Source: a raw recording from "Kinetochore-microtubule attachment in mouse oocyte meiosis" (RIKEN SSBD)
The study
The authors examine how the stability of kinetochore-microtubule attachments is controlled during meiosis I in mouse oocytes, including the roles of Aurora B/C kinase, phosphatase and stretching of the bivalents (paired homologous chromosomes).

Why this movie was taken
It is one recording of a set following kinetochores and chromosomes in live oocytes with the Aurora B/C inhibitor AZD1152. The archive says the drug was added 3 h after nuclear envelope breakdown, but the frame of addition is not recorded, and the set may include untreated controls. It is one of two recordings in this session, probably consecutive parts; the stage at the first frame is not recorded. Left: confocal fluorescence, maximum projection of 17 planes 1.5 µm apart, so depth is lost; green is mEGFP-CENP-C (kinetochores), magenta is H2B-mCherry (chromosomes). Right: transmitted light, middle plane only; the large round object there is not identified. 149 frames about 5.14 min apart, 0 to 761.3 min; field 30 µm, 0.119 µm per pixel. Fourteen frames are missing and black. Whole-field jumps are probably microscope re-centring. Images are smoothed, with fixed contrast and uncorrected bleaching. Microtubules are not labelled.

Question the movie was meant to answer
How do the positions and arrangement of kinetochores and chromosomes change over time in an oocyte that may have been exposed to an Aurora B/C inhibitor?

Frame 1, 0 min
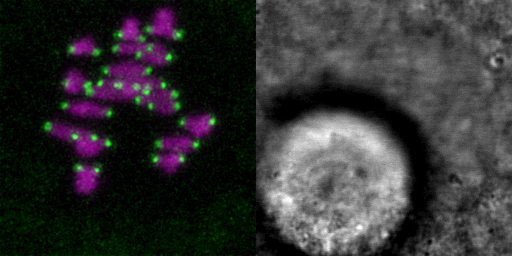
This is a mouse oocyte in meiosis I, with H2B-mCherry marking its chromosomes and mEGFP-CENP-C marking the kinetochores. Mouse oocytes normally carry 20 bivalents, each a pair of homologs held together by crossovers and arm cohesion. Each homolog's two sister kinetochores act largely as one unit. When microtubules pull the two homologs toward opposite poles, the bivalent stretches, and from other work this tension helps stabilise correct attachments. Aurora B/C phosphorylates kinetochore proteins to weaken microtubule binding, while phosphatases oppose it. The experiment asks how kinetochores and chromosomes behave if AZD1152 blocks that kinase, although exposure in this oocyte is not established.

The homologs are still joined, so anaphase I has not begun. Many bivalents carry CENP-C foci at opposite ends, about 3 to 5 µm apart, and lie roughly parallel. They are therefore probably bioriented under opposing pulls on a shared, unseen spindle axis. Outlying bivalents have closer kinetochores with chromatin bulging away from the group, probably arms pushed outward from the spindle. The bivalents spread over about 22 µm and sit at uneven positions along the presumed axis, without a tight plate, which suggests prometaphase I with alignment incomplete.

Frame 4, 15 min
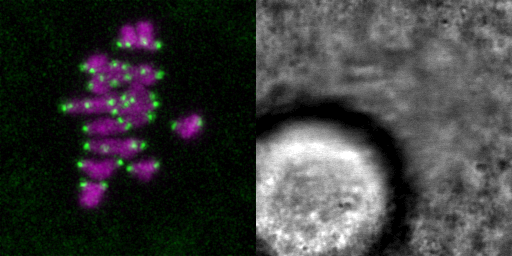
The bivalents are congressing: they move along the presumed spindle axis into a narrower band, as expected when kinetochore pulling and pushing on the arms centre paired homologs. The main group now spans about 12 µm along that axis, against about 20 µm for the whole set at the start, while its length across the axis stays near 22 µm. This is therefore rearrangement along the axis, not general compaction. Most of it happened after 5 min, when three bivalents still lay off to one side. By 15 min only one is clearly detached and another sits at the band's edge; the third has probably joined the band.

The detached bivalent's CENP-C foci are about 3 µm apart along the axis, so it may be bioriented but not yet centred. One bivalent looks stretched to nearly 6 µm at 5 min, consistent with strong opposing pulls. The homologs remain joined, so this is still prometaphase, and congression alone does not reveal whether Aurora B/C is inhibited.

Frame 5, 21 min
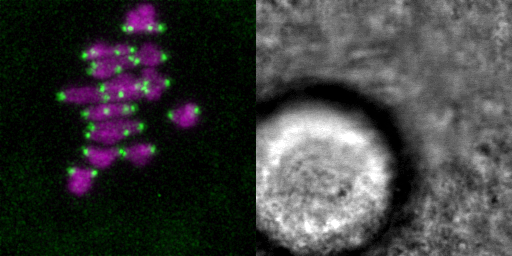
Congression has slowed into individual adjustments: the bivalents still slide along the presumed spindle axis, but the main group has not narrowed further and spans about 12 to 13 µm. The two outermost bivalents at one edge of the group, whose chromatin bulged separately at 15 min, now overlap at nearly the same axial position. At the opposite edge, the last bivalent has instead slipped more than 1 µm off-centre relative to its neighbour, while keeping its CENP-C foci about 2.5 to 3 µm apart. Two bivalents near it still lie end to end, with facing kinetochores now closer together.

The detached bivalent remains outside the group, its foci still about 3 µm apart along the axis. Opposing pulls without centring suggest the kinetochore and arm forces are not yet balanced at the equator. Small slips in both directions are ordinary in prometaphase and do not reveal Aurora B/C activity.

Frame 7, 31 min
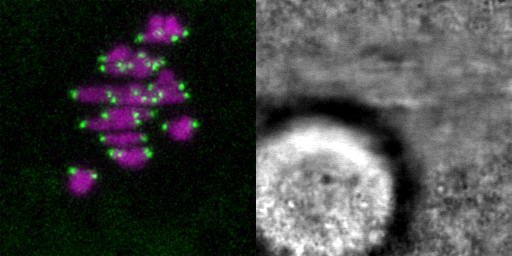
The detached bivalent is now congressing. The gap along the presumed spindle axis between its inner CENP-C focus and the nearest neighbouring focus shrinks steadily, from about 4 µm to 2.5 and then just over 1 µm, while its own foci stay 3 to 3.5 µm apart. It therefore moves as a joined pair, probably with both homologs attached and the balance of pulling and arm-pushing forces favouring the equator.

The two end-to-end bivalents also slide together, and by 31 min they overlap at the same axial position with doubled foci at each end. Centring is not uniform, however. After 26 min, the outermost bivalent at that edge falls further behind, ending about 5 µm off the group's centre, and the two at the opposite edge slide partly apart again.

Homologs remain joined and the group still spans about 13 µm, so this is still prometaphase. These mixed movements do not show whether AZD1152 is acting.

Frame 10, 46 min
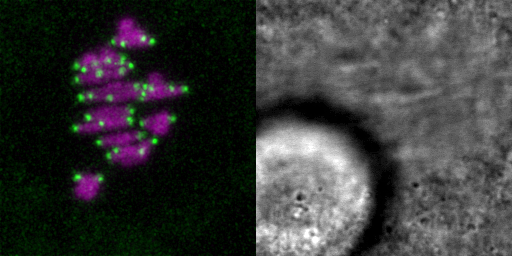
The oocyte is still in prometaphase I: bivalents on the flanks are shifting toward the equator, but those inside the band keep sliding past one another. By 46 min, the formerly detached bivalent reaches the group's edge. After little progress by 36 min, it moves about 3 µm inward relative to the bivalents beside it, so its inner CENP-C focus now overlaps their axial range. Its foci stay about 3.5 µm apart, so it moves as a joined, probably bioriented pair. The two bivalents at one plate edge also regain a shared axial position, with paired foci facing each way. The trailing bivalent at the opposite edge is still off-centre.

Inside the group, one pair slides apart at 36 min and overlaps again by 46 min, while another pair returns to nearly end to end. The group therefore still spans about 13 µm. Such sliding needs only microtubules growing and shortening at attached kinetochores, not detachment, so it does not reveal Aurora B/C activity.

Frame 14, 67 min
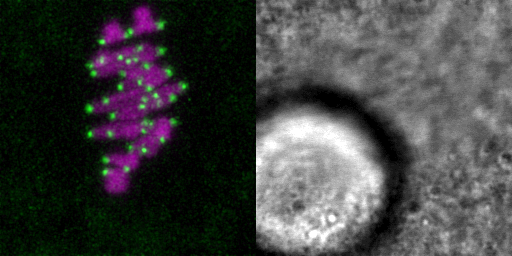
The bivalents make large excursions toward both presumed poles and then return, so chromosome position is still dynamic in prometaphase I. By 57 min, one bivalent projects from each side of the band, and CENP-C foci spread across about 16 µm along the axis. Each projecting bivalent has thin chromatin roughly 4.5 to 5.5 µm long, probably a joined pair stretched by opposing pulls. Both still project at 62 min but are back in the band by 67 min, when the foci span about 11 µm, narrower than before.

The trailing edge bivalent, about 5 µm off-centre at 46 min, now lies at its neighbour's axial position. The formerly detached bivalent also merges with the band by 67 min. At the opposite edge, two bivalents slide nearly end to end from 62 min. The bivalents tilt together, suggesting spindle or whole-oocyte rotation.

Reversible excursions could reflect imbalanced pulling or briefly altered attachment; with microtubules unlabelled, they do not reveal Aurora B/C activity.

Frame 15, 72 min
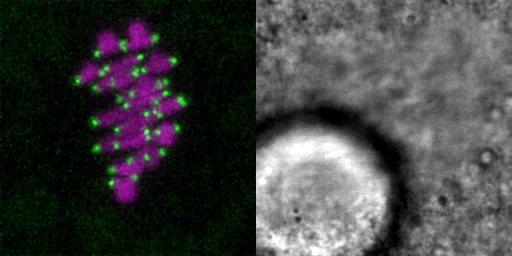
The bivalents are still sliding along the presumed spindle axis while remaining joined, so the compact band of 67 min was not a settled metaphase plate. The clearest change is next to the end-to-end pair at one plate edge. Two bivalents that largely overlapped at 67 min move apart toward opposite presumed poles by about 3 µm in total, and at 72 min their facing CENP-C foci lie close together near the equator. Each keeps its own foci about 3 to 4 µm apart along the axis, so both are probably bioriented and each is now off-centre. Unequal microtubule growth and shortening at their two ends could cause this without detachment.

The edge pair stays end to end, its chromatin bulging outward, probably because spindle forces push the arms away. Two mid-group bivalents shift slightly inward, so the CENP-C foci still span about 11 to 12 µm overall. This trading of positions is consistent with prometaphase and remains uninformative about Aurora B/C activity.

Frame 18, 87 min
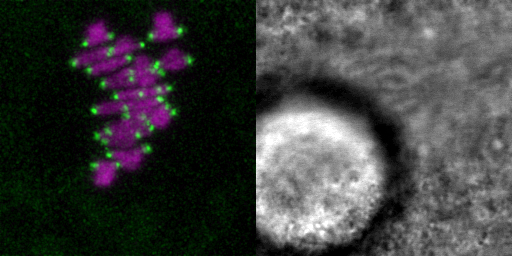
The plate is loosening again because several bivalents slide off the equator, but homologs are not separating. The end-to-end pair at one edge shows it best: their facing CENP-C foci, almost touching at 72 min, are more than 4 µm apart by 82 min and move only slightly farther by 87 min. Each partner keeps its own two foci about 3 to 3.5 µm apart, so these are two whole bivalents moving toward opposite presumed poles, probably still bioriented, rather than early anaphase I.

At the opposite edge, the outermost bivalent slides nearly 2 µm poleward past its neighbour. Between 82 and 87 min, one bivalent near the separated pair also projects from each side of the band, widening the foci's axial span to about 13 to 14 µm.

Pulling at one end probably outweighs the arm-pushing force that normally recentres them. The excursions at 57 min reversed, so these may too, and they do not yet indicate Aurora B/C inhibition.

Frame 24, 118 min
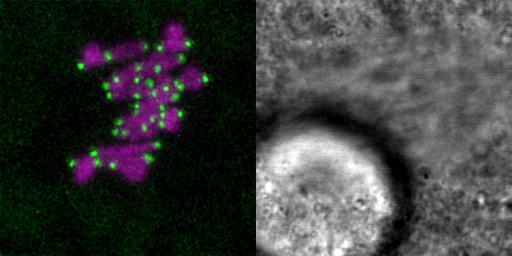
The bivalents are losing alignment on a larger scale, mostly as joined pairs sliding poleward, so the oocyte remains in prometaphase I. By 93 min, one bivalent has left the band completely and a second projects from the same side; by 103 min both sit clear of it. Each keeps CENP-C foci about 3.3 µm apart along the presumed spindle axis, so they are probably bioriented but unequally pulled. Both move back by 113 min, though the first still sits at the band's edge at 118 min.

Other displacements persist. The separated edge pair does not reunite: their facing foci stay mostly 5 to 7 µm apart, while a thin bivalent shuttles through the gap between them. At the opposite edge, two overlapping bivalents part by 108 min, leaving about 2 µm between facing foci.

At 118 min, a thin chromatin strand there spans about 7.5 µm between its end foci: either one strongly stretched bivalent or two overlapping in projection. The persistent misalignment suggests weak centring, but could have causes other than Aurora B/C inhibition.

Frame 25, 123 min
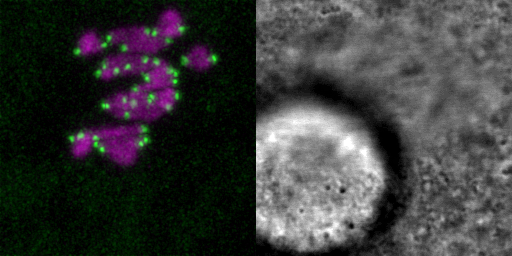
The oocyte is still in prometaphase I, and recentring has failed again for one bivalent. The one left at the band's edge at 118 min slides back out, more than 1.5 µm poleward relative to its neighbours, and its chromatin is now clear of the band. Its CENP-C foci remain about 3.4 µm apart along the presumed axis, so it moves as a joined, probably bioriented pair, with pulling toward one pole temporarily stronger. The repeated excursion fits weak or fluctuating centring better than steady congression.

The widely separated edge pair stays apart, and a second elongated bivalent has probably shifted closer to the thin one between them. At the opposite edge, the long strand persists, but more foci are resolved along it, making overlapping bivalents somewhat more likely than one extremely stretched bivalent, though resolved sister kinetochores could look similar. Homologs have not segregated, and Aurora B/C activity remains undetermined.

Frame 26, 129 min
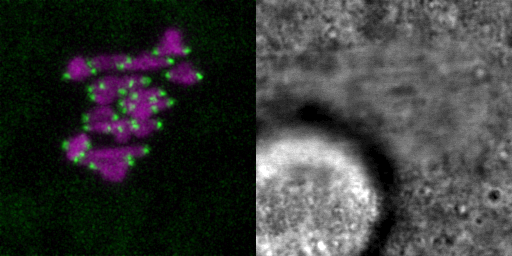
The bivalents remain dynamic and unaligned, with one recentring while others move poleward, so overall order does not improve and the oocyte is still in prometaphase I. The detached bivalent turns back: relative to the middle of the group it slides about 1 µm or more inward, and its inner CENP-C focus again overlaps the band's axial range. Its own foci stay about 3.5 µm apart, so it probably reverses as a bioriented pair.

The widely separated edge pair moves farther apart, with the gap between facing foci growing from about 5 to over 7 µm. Between them, two thin bivalents that overlapped at 123 min probably slide apart to lie nearly end to end. Net pulls on neighbouring bivalents therefore appear to vary independently. At the opposite edge, the long chromatin strand persists and one bivalent bulges more distinctly away from it.

Homologs remain joined. Poor centring continues, but Aurora B/C inhibition cannot be inferred from it.

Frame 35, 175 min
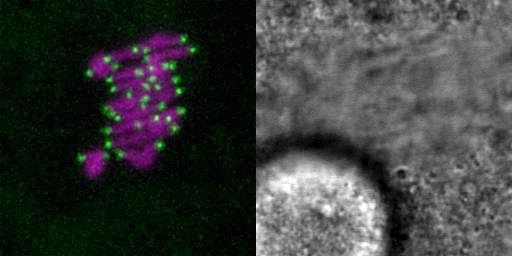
The bivalents recentre as a group, reversing much of the earlier loss of alignment, but the oocyte has not clearly reached a stable metaphase I. The bivalent that had been returning at 129 min merges with the band by 144 min. Centring is not steady: from 154 to 165 min several bivalents still project toward both presumed poles, then between 165 and 175 min most slide inward. The central CENP-C foci narrow from about 11-12 to 9 µm along the axis, and many bivalents now lie parallel with foci facing each side, as expected if biorientation predominates.

The separated edge pair also converges, its facing foci going from about 7 to 3-4 µm apart. At the opposite edge one bivalent moves clear of the band and stays out, foci about 3 µm apart, so it is probably bioriented but unevenly pulled.

The weak centring I inferred earlier was therefore not permanent, though the tight band at 67 min also loosened. Homologs remain joined; Aurora B/C activity is still undetermined.

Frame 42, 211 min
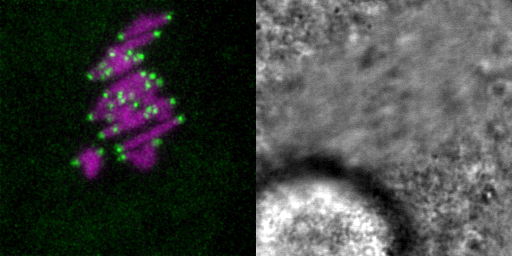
The recentring at 175 min was again temporary. Bivalents at the two flanks of the band drift off the equator while those in the middle stay aligned, so the oocyte is still in prometaphase I. At the flank farthest from the detached bivalent, two neighbours lie nearly end to end by 195 min. By 211 min another bivalent projects toward one presumed pole, its end foci about 6 µm apart. The middle CENP-C foci still span only about 9 to 10 µm. At the other flank, the detached bivalent moves out by 180 min, partly returns by 206 min and remains outside, its foci steadily about 3 µm apart.

Beside it, a thin chromatin strand becomes distinct from 201 min, about 8 µm long with foci mainly at its ends. It is probably one bivalent strongly stretched by opposing pulls, although overlap in projection remains possible. The bivalents tilt together, suggesting the spindle or oocyte rotates. Strong pulling without even centring could reflect stable attachments, but does not establish Aurora B/C inhibition.

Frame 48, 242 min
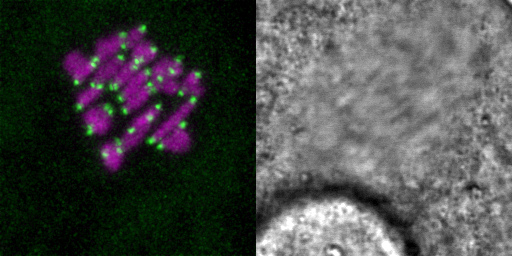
The oocyte is still in prometaphase I, and its bivalents now spread along the presumed spindle axis as whole units. The flank bivalent projecting at 211 min slides back by about 221-226 min, shortening the set's overall span from about 17 to 14 µm. The middle loosens instead: its CENP-C foci widen from about 9-10 to 13 µm, most clearly from 231 min. By 242 min several bivalents sit in uneven rows on either side of the equator. Most of these keep foci at both ends, about 3 µm apart, so the rows are probably joined, bioriented pairs rather than segregating homologs.

The formerly detached bivalent stays off-centre while others reach its side; its foci draw closer, to about 2 µm, suggesting weaker tension or tilt in depth. The long strand shortens slightly to 7 µm but stands alone with foci mainly at its ends, strengthening the case for one stretched bivalent. The shared axis rotates about 15-20°. Uneven pulling continues, but does not reveal Aurora B/C activity.

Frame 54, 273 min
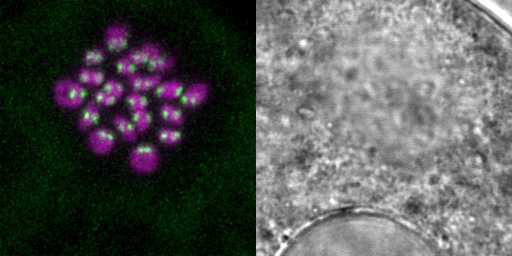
The spindle probably swings until its long axis points nearly along the line of sight, so the bivalents are now seen end-on. Between 247 and 257 min all the long, parallel bivalents become compact bodies together, and the streaked clear zone in the transmitted view becomes rounder and less striped. A simultaneous loss of tension could also draw CENP-C foci together, but tilt better explains so uniform a change. Their 1 to 2 µm spacing is therefore foreshortened and cannot measure stretch. From 257 to 273 min the pairs turn their shared orientation by close to a right angle, while the bivalents largely keep their neighbours, as expected if the near-vertical axis wobbles.

About 20 separate bodies are now resolved, most with foci for both homologs, so the bivalents appear intact. The largest, at the rim, keep their kinetochores inward and bulk chromatin outward, supporting my earlier inference that the spindle pushes arms outward. Axial alignment is now hidden in depth, so neither improved congression nor Aurora B/C inhibition can be judged.

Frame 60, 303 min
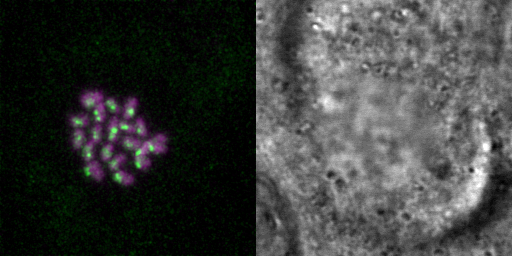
The oocyte enters anaphase I: homologs separate, largely along the line of sight. By 283 min bivalents lengthen and their CENP-C foci spread, from tilt or stretching; at 288 min many bodies look partly divided. By 293 min more than about 30 smaller bodies are visible, most with one focus or a close doublet, so the joined pairs have come apart. Separase cleavage of arm cohesin normally triggers this, while protected centromeric cohesin keeps sisters together, which fits the doublets.

At 298 min one set remains, plus a few faint H2B pieces without CENP-C, probably trailing arms of the partner set, whose kinetochores have already left the imaged depth. By 303 min about 18 to 20 chromosomes remain, gathered within roughly 11 µm. The new curved borders in transmitted light probably reflect cortical reshaping or polar body extrusion. This supports the end-on spindle inferred earlier. With half the chromosomes unseen, neither accurate segregation nor Aurora B/C inhibition can be judged.

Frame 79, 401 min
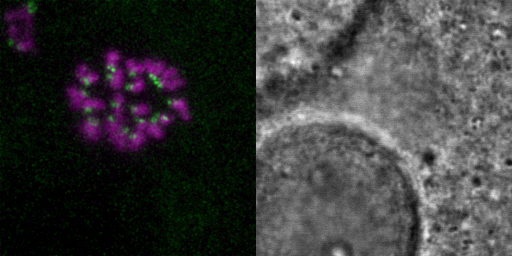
The oocyte finishes meiosis I and moves into meiosis II without forming an interphase nucleus. At 319 to 334 min the retained chromosomes pack into a mass about 10 by 7 µm with CENP-C foci crowded along one side, as expected in late anaphase or telophase when kinetochores lead poleward and arms trail. CENP-C signal also spreads over the chromatin between the foci, peaks at about 324 to 340 min and is gone by 365 min, when the set's total CENP-C is roughly half that at 350 min. H2B is no brighter, so packing alone does not explain it; CENP-C probably binds chromatin differently at meiosis I exit.

The mass loosens by 350 min and spreads to about 18 µm by 370 min, still condensed, probably as a meiosis II spindle assembles and re-attaches them. Centring is poor at first: a short file of chromosomes extends from the set at 376 min, and at 381 min one chromosome stands clear on each side, the two about 17 µm apart. The one still outside at 386 min carries its CENP-C near its outer end, suggesting poleward pulling. It rejoins by 401 min, when the set forms a rounded group about 14 by 12 µm, probably seen partly end-on. Many chromosomes carry closely paired foci, consistent with sisters still joined at centromeres.

A second, dimmer H2B mass with CENP-C enters view at 386 min, across a cell border, and is probably the polar body's set. Segregation therefore reached completion, but overlap prevents a reliable count, and Aurora B/C activity remains undetermined.

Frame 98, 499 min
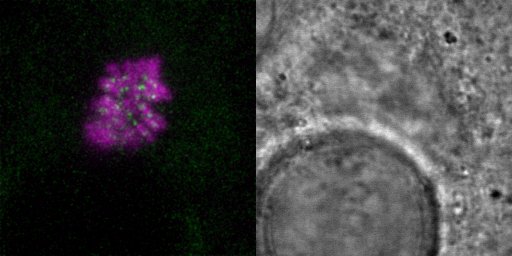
The oocyte holds its condensed chromosomes on a meiosis II spindle and may be approaching metaphase II, but the set is not yet a compact plate. At 417 and 432 min the chromosomes form a rosette about 13 µm across, with chromatin pointing outward and CENP-C foci mostly nearer the middle. This fits a plate seen nearly end-on, with arms pushed to its rim by the spindle.

By 468 and 484 min the rosette becomes a narrower, oblique band whose foci lie mainly inside the chromatin. The spindle has probably tilted toward a side view: faint streaks in the transmitted view run roughly across the band, as spindle fibres would. Some real compaction may contribute. The band does not stay closed: a gap opens inside it at 489 min and has largely filled by 499 min, when the group is about 10 by 11 µm and still partly oblique, so alignment is hard to judge.

No second set separates, so sister chromatids are not visibly entering anaphase II. Unfertilised mouse oocytes normally arrest at metaphase II, because Emi2 restrains APC/C. The probable polar-body chromatin leaves view by 432 min and only grazes the edge again at 478 min. Aurora B/C activity remains undetermined.

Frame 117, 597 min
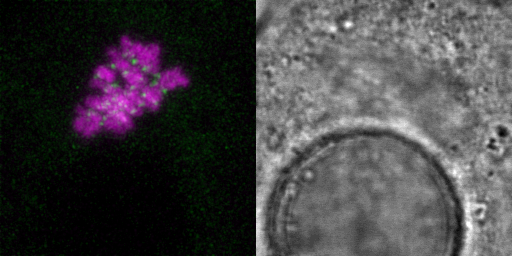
The oocyte remains condensed in meiosis II, but its chromosomes do not hold a stable metaphase plate. Between 514 and 545 min the group reorganises from a loose, radiating arrangement into an oblique band about 13 to 14 µm long, with elongated chromosomes lying parallel across it. The spindle has probably turned toward a side view with its axis across the band, although better alignment could contribute.

That order is lost by 566 min. One chromosome or small cluster sits at the edge, and by 581 min a gap opens within the group while another CENP-C-bearing body stands out from one side. At 586 min this body lies about 2 µm clear of the rest, with CENP-C foci on the side facing the group and chromatin outward, so its kinetochores are not leading it away. By 597 min the gap has largely closed and chromatin projects from the same side, so the stray has probably returned to the edge. Rotation alone would not readily open such gaps, so individual chromosomes are probably drifting and returning under unbalanced spindle forces.

No two sets separate, so anaphase II is not visible. Poor alignment could reflect Aurora B/C inhibition, but also ageing or imaging stress.

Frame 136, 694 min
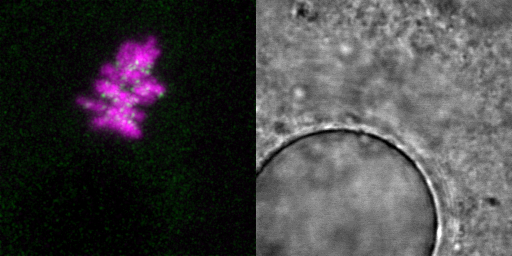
The oocyte remains in meiosis II with a spindle that still organises its chromosomes but does not hold them in a tight plate. By 628 min the chromosomes have become distinct, elongated bodies lying parallel across the band, probably because the spindle turned side-on again. Some of the disorder I read at 566 to 597 min may therefore have been tilt.

Alignment then fluctuates. Thin chromosomes extend from both flanks at 664 and 679 min, stretching the group to about 12 µm along the presumed axis; by 694 min one flank has drawn in, leaving a thin projection mainly on the other. In the clearest projections, CENP-C foci lie nearer the equator than the chromatin tip, so arms extend poleward and kinetochores do not lead. This fits telocentric sisters still joined near their centromeres, not anaphase II.

Unequal forces probably cause these shifts. They fit faulty attachment correction, including Aurora B/C inhibition, but also ageing or imaging stress.

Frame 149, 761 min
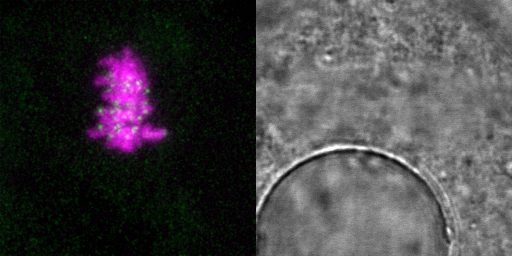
The oocyte ends the movie still condensed in meiosis II, with a largely side-on spindle that gathers most chromosomes into a band but repeatedly lets a few stray. A thin chromosome projecting at 715 min still projects at 725 min and is no longer seen there by 730 min. At 736 to 741 min both flanks are nearly even, about 7 to 9 µm apart, the tightest plate since meiosis II began. Order is brief: a chromosome projects from one flank at 746 min and one from each at 751 min. At 761 min most of the band is about 6 µm wide, but near one of its ends a chromosome reaches 2 to 3 µm toward one presumed pole and a shorter projection points toward the other. Individual poleward slips and returns probably explain this, though plate rotation could make one stray look like several.

Kinetochores do not always trail the arms: several CENP-C foci lie at the outer flanks, and the last stray probably carries one at its tip, suggesting poleward pulling. No two sets separate, so anaphase II is not visible. Aurora B/C inhibition remains possible but unproven.

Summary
In a meiosis I oocyte, microtubules pull homologous kinetochores toward opposite poles while crossovers and cohesion hold each bivalent together. From other work, the resulting tension helps stabilise correct attachments, and Aurora B/C weakens incorrect ones. Here, joined bivalents, mostly with CENP-C foci at both ends, gather toward the equator by 15 min. They then slide along the presumed spindle axis for hours: the band tightens at 67 min, disperses by 118 to 129 min, recentres by 175 min and loosens again by 242 min. Meanwhile the set shortens across that axis, from about 22 µm to about 15 to 17 µm by 175 min. Their mostly retained spacing suggests bioriented but unevenly pulled pairs. By 257 min the spindle is probably seen end-on, and about 40 foci on about 20 bodies show the pairs still intact. Homologs separate at about 283 to 293 min, and one set of roughly 18 to 20 chromosomes is left in view by 303 min. A second, probable polar-body set appears at 386 min. The retained chromosomes stay condensed, scatter briefly at 376 to 386 min and enter meiosis II, forming a rosette and then bands. The band is tightest at about 736 to 741 min, but individual chromosomes still stray up to 761 min, without visible anaphase II.

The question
The movie answers it partly. It shows rearrangement clearly from 0 to 242 min: bivalents congress, make reversible excursions and do not keep a tight plate, while CENP-C foci mostly stay separated at bivalent ends (0, 67 and 129 min). The transition to separated chromosomes is visible between 283 and 303 min, but probable end-on viewing hides alignment just beforehand and the poleward movement itself. Overlap prevents checking every pair or counting both sets. The movie does not show whether AZD1152 acted or caused these behaviours: exposure is unmarked, microtubules are unlabelled and no control of the same stage is available. First-part recordings of three other oocytes in the set begin before or near nuclear envelope breakdown and end with bivalents still loosely scattered, their foci typically about 2 µm apart, against about 3.3 µm for isolated bivalents in the first 100 min here. Tilt shortens some of those distances, and normal maturation could account for the difference as well as the drug. Uneven alignment with persistent stretch is compatible with stable attachments, but is not evidence of inhibition.

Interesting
First, bivalents move off-centre while often keeping their foci about 3 to 3.5 µm apart (93 to 129 min). Biorientation and centring may therefore be partly separable. I am moderately confident; tracking kinetochores in 3D with labelled, cold-stable microtubules, with and without AZD1152, would test it.

Second, bivalents at the rim bulge outward while their kinetochores face inward (0 and 129 min), and this remains visible in the probable end-on view at 273 min. Spindle microtubules or chromokinesins may exclude the arms. I am confident of the shape but not the cause; imaging microtubules after inhibiting the chromokinesin Kid could distinguish these.

Third, CENP-C changes in a step rather than fading. During meiosis I exit it spreads over the retained chromatin (about 300 to 350 min), then total signal on the set falls by about half between 350 and 365 min and settles lower by about 412 min, without further decline to 761 min. Steady bleaching or slow kinetochore decay would not give that course; altered CENP-C binding at the meiosis I to II transition, with some effect of packing and projection, is more likely. Meiosis II chromosomes keep straying for hours although CENP-C does not fall further. In other work, inhibiting Aurora B/C in metaphase II oocytes causes misalignment, mostly of single chromatids among the first to stray [PMC11442388], but ageing or imaging stress could also do so here. I am confident of the step and the straying, and unsure of their causes; unimaged, age-matched oocytes stained for endogenous CENP-C would test it.

